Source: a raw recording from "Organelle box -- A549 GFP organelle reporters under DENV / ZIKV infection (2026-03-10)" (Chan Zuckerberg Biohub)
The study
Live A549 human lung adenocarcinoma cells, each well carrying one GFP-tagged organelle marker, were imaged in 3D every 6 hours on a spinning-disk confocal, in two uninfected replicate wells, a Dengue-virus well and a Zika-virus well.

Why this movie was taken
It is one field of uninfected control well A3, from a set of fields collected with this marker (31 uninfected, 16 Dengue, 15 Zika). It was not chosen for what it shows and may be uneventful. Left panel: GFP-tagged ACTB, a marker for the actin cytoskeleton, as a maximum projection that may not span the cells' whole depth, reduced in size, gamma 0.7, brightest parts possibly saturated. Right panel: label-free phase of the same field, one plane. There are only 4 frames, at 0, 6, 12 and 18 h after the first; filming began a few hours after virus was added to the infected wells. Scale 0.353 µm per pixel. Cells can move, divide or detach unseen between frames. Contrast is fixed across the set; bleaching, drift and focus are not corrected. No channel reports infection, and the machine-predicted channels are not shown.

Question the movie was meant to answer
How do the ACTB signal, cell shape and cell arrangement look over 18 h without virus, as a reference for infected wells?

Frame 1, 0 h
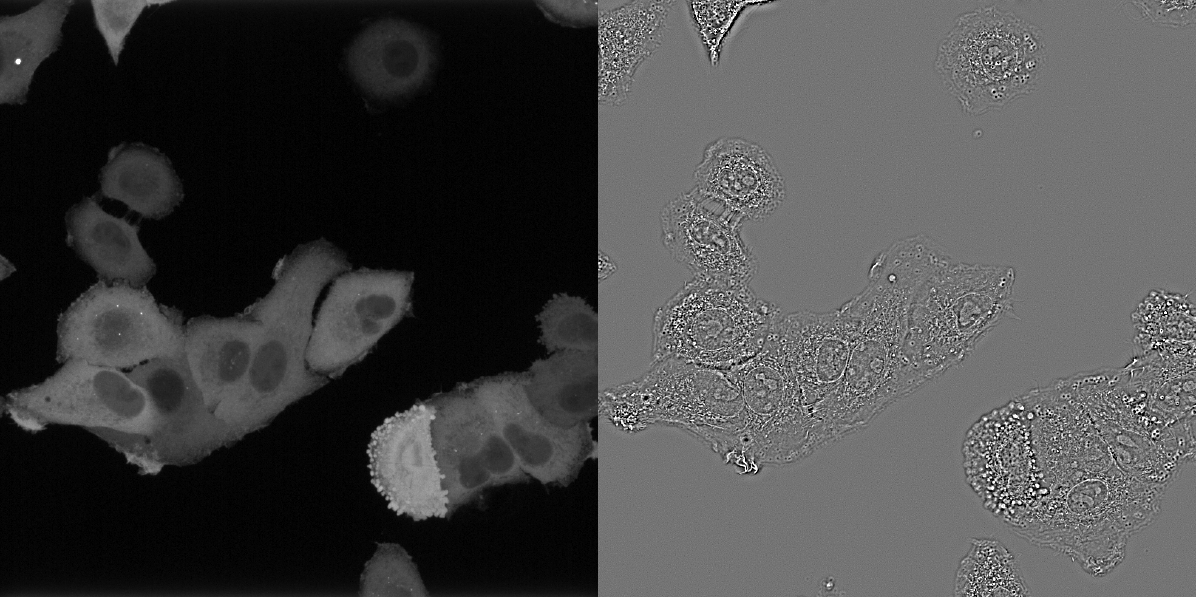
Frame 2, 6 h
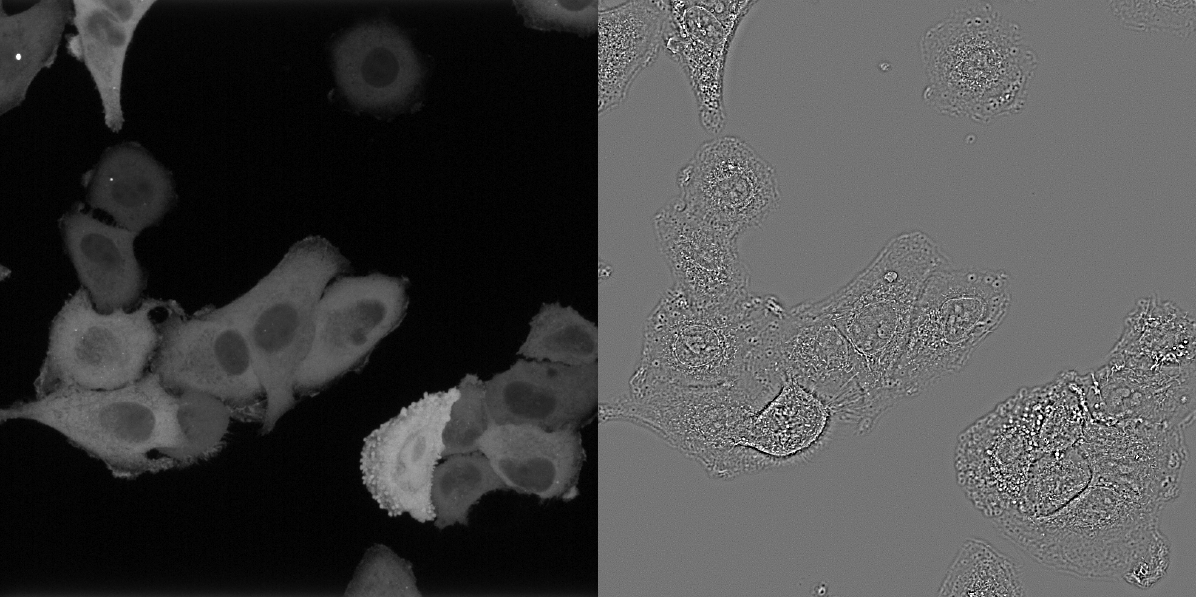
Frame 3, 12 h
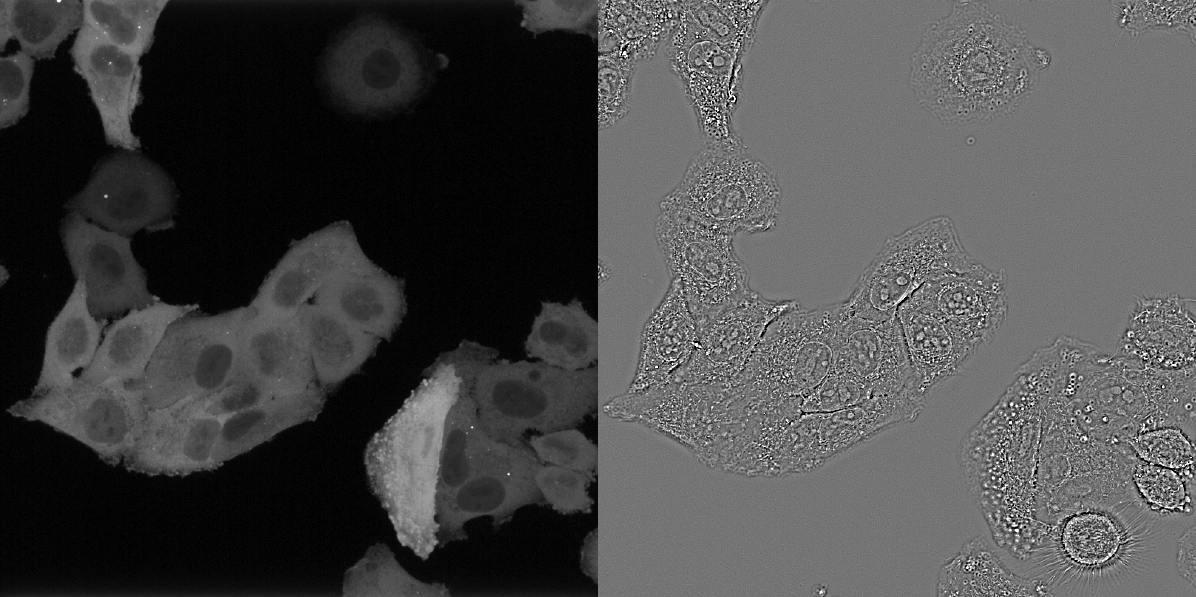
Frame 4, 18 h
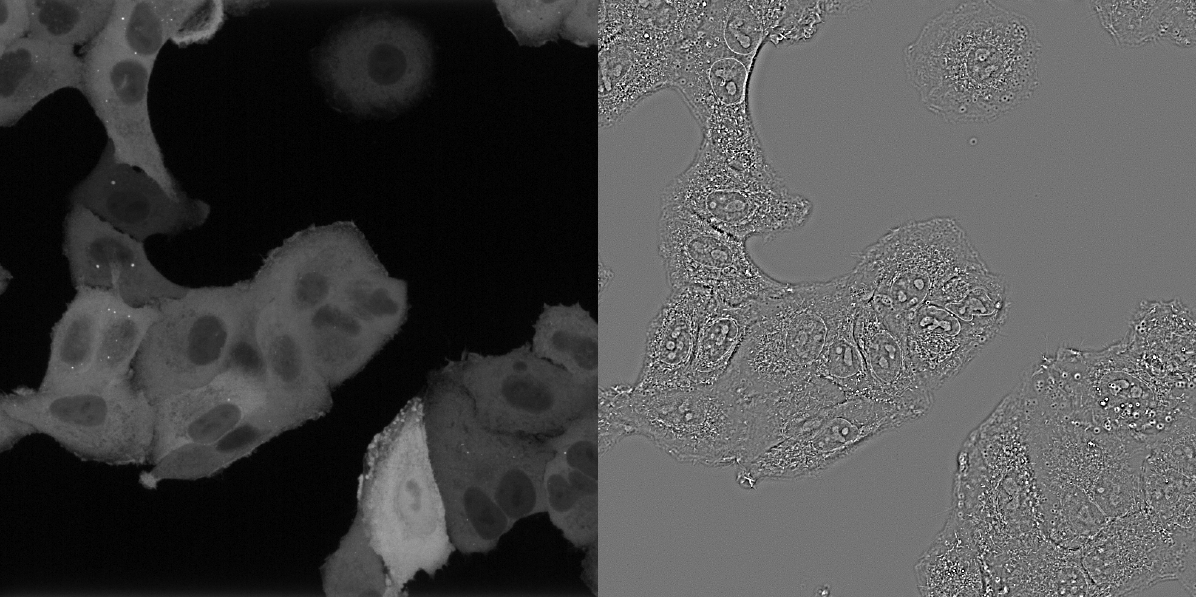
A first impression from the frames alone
Blebs disappear where the cell is touched, and a second contact appears to repeat the effect. At 0 and 6 h rounded ACTB-rich blebs line most of the outline, including parts of the border with the neighbour. At 12 h that border is smooth while the free margin, including its lower part, still carries blebs. At 18 h the dim cell from below abuts the lower flank, and that stretch looks largely bleb-free while the untouched upper flank keeps its knobs. A second contact in the same cell makes local cortical stabilisation by adhesion (inference) somewhat more likely than general recovery alone. The smoothing could still come from overlap hiding the blebs or from the whole cell recovering gradually.

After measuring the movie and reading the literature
Blebs fade in one cell; contact not shown
One brightly labelled cancer cell lost surface knobs on some of its edges as it spread and neighbours closed around it, but an unlabelled neighbour already lay beside a knobbed edge, and a similar cell in another well lost knobs along untouched edges, so touch is not shown to be the cause.

The decisive tests, z-slices, fast imaging and junction perturbation, cannot be run on four projected frames. What follows concerns one strongly ACTB-labelled A549 cell whose outline carries rounded knobs, probably blebs. The first reader proposed that they vanish where neighbours touch it, twice. The images support part of the description but not the cause.

The border with the visible neighbour becomes smoother: 0.60, 0.33, 0.31 and 0.17 µm over the four frames. Spot counts along it do not fall (5.9 to 10.3 per 100 µm²), probably because they pick up the intensity step. When the dim cell reaches the lower-left flank by 18 h, knob density there drops from 9.9 to 2.2 per 100 µm², while the free upper-left flank stays at 13-14. The outline roughness of that touched stretch is not clearly low, and the maximum projection may hide knobs at the overlapping edge.

The contact map was incomplete. Phase reveals a neighbour with essentially no GFP beside the lower margin at 0 and 6 h. At 12 h a round, mitotic-looking GFP-dark cell is there, and at 18 h GFP-dark cells fill the notch that looks empty in GFP. In the first two frames the margin beside this cell carried 12-13 knobs per 100 µm², close to the free flank. Adjacency alone therefore did not prevent knobs, although membrane contact itself is inferred. By 18 h strong knobs there were few, but the outline had turned spiky rather than smooth.

Other cells count against contact as a requirement. In 2 of 5 opened movies a cell lost knobs on free margins: clearly measured in uninfected2_6 (right margin 0.56 to 0.20 µm), mainly visual in uninfected2_7 (roughness ranges overlap). The uninfected2_6 cell also shows the smooth-touched, knobbed-free arrangement at 0 and 6 h. In 0 of 5 did loss specifically follow a new contact.

The best account, at about 50%, is uneven loss of blebbing as this cell spread and was enclosed. Phase spheres fell from 69 to 14 per 1000 µm² as thresholded area rose from 770 to 1153 µm², though focus could contribute and not every strip declined. The persistent upper-left knobs speak against uniform recovery, and keep a slow local contact effect possible.

The nearest opened paper reports blebbing that subsides as stem cells spread. E-cadherin limits bleb sites in germ cells, and compression quiets carcinoma cells. Only one more example is new. No paper accompanies the record. For this dataset, GFP outlines alone can miss unlabelled neighbours.

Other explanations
1. Local suppression by mature cell-cell contact (about 25%).
- For: at 18 h, in this 1 cell, surviving knobs are on the free upper-left flank and touched margins have fewer; 1 cell in uninfected2_6 shows the same arrangement at 0 and 6 h.
- Against: knobs beside the dark cell and GFP neighbour at 0 and 6 h; free-margin loss in other cells. A contact effect needing hours is not excluded. No junction marker.

2. Overlap or projection hides knobs (about 20%).
- For: maximum projection that may not span the cell; the dim cell's edge lies along or over the lower-left flank; low contrast against a grey neighbour biases touched counts down.
- Against: knobs were detectable against the grey neighbour at 0 and 6 h. Only z-slices could settle it.

3. Contrast, saturation, bleaching or focus alone (about 5%).
- Against: negligible saturation, stable grey level, sharp knobs on the upper-left flank in the same 18 h frame.

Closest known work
Nearest opened: PMC6414319 (passages). Dynamic blebbing of freshly plated stem cells subsides, then cells attach and spread; laminin/FAK stops it. Same: blebbing ends as cells spread. Differs: stem cells, about an hour, matrix rather than neighbours. Left as new: only one uneven, uninfected A549 example, without a mechanism.
- PMC7588466 (passages): zebrafish germ cells; E-cadherin coupling to neighbours slows actin flow and confines the bleb-forming region, and depletion raises bleb frequency. Closest to the contact idea. Differs: migrating embryonic cells, perturbations, seconds resolution.
- PMC10110502 (passages): germ cells bleb less often where surrounding cells have higher cortical tension. Differs: tissue-wide, in vivo.
- PMC9016622 (passages): gentle contact compression attenuates spontaneous blebbing in MDA-MB-231 carcinoma cells. Differs: a PDMS press, not a neighbour.
- PMC10778383 (not opened, abstract): cells in one culture differ in blebbing with vimentin distribution.
- No A549 report of local bleb loss at a new neighbour was found in the searches made.

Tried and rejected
- Automatic labelling of free, GFP-touched and dark-touched margin: rejected, because one threshold falls inside the knobbed fringe at 12 and 18 h and mislabels the cell's own thin edge as neighbour. Its areas and whole-cell phase sphere counts were kept.
- Patches chosen as empty background in checks contained cells; not used.
- Edge tracing at threshold 80 in uninfected2_6 and 45 in uninfected2_7 gave zeros where segmentation failed; discarded.
- Knob counts along the GFP-neighbour border disagree with the roughness (they do not fall); roughness preferred because the counts track the intensity step at 18 h.
- DENV_6 cell with large blebs facing close neighbours: not used; infected well, visible gaps, possibly dying neighbour.
- uninfected1_10 and ZIKV_6: visual survey of GFP only.

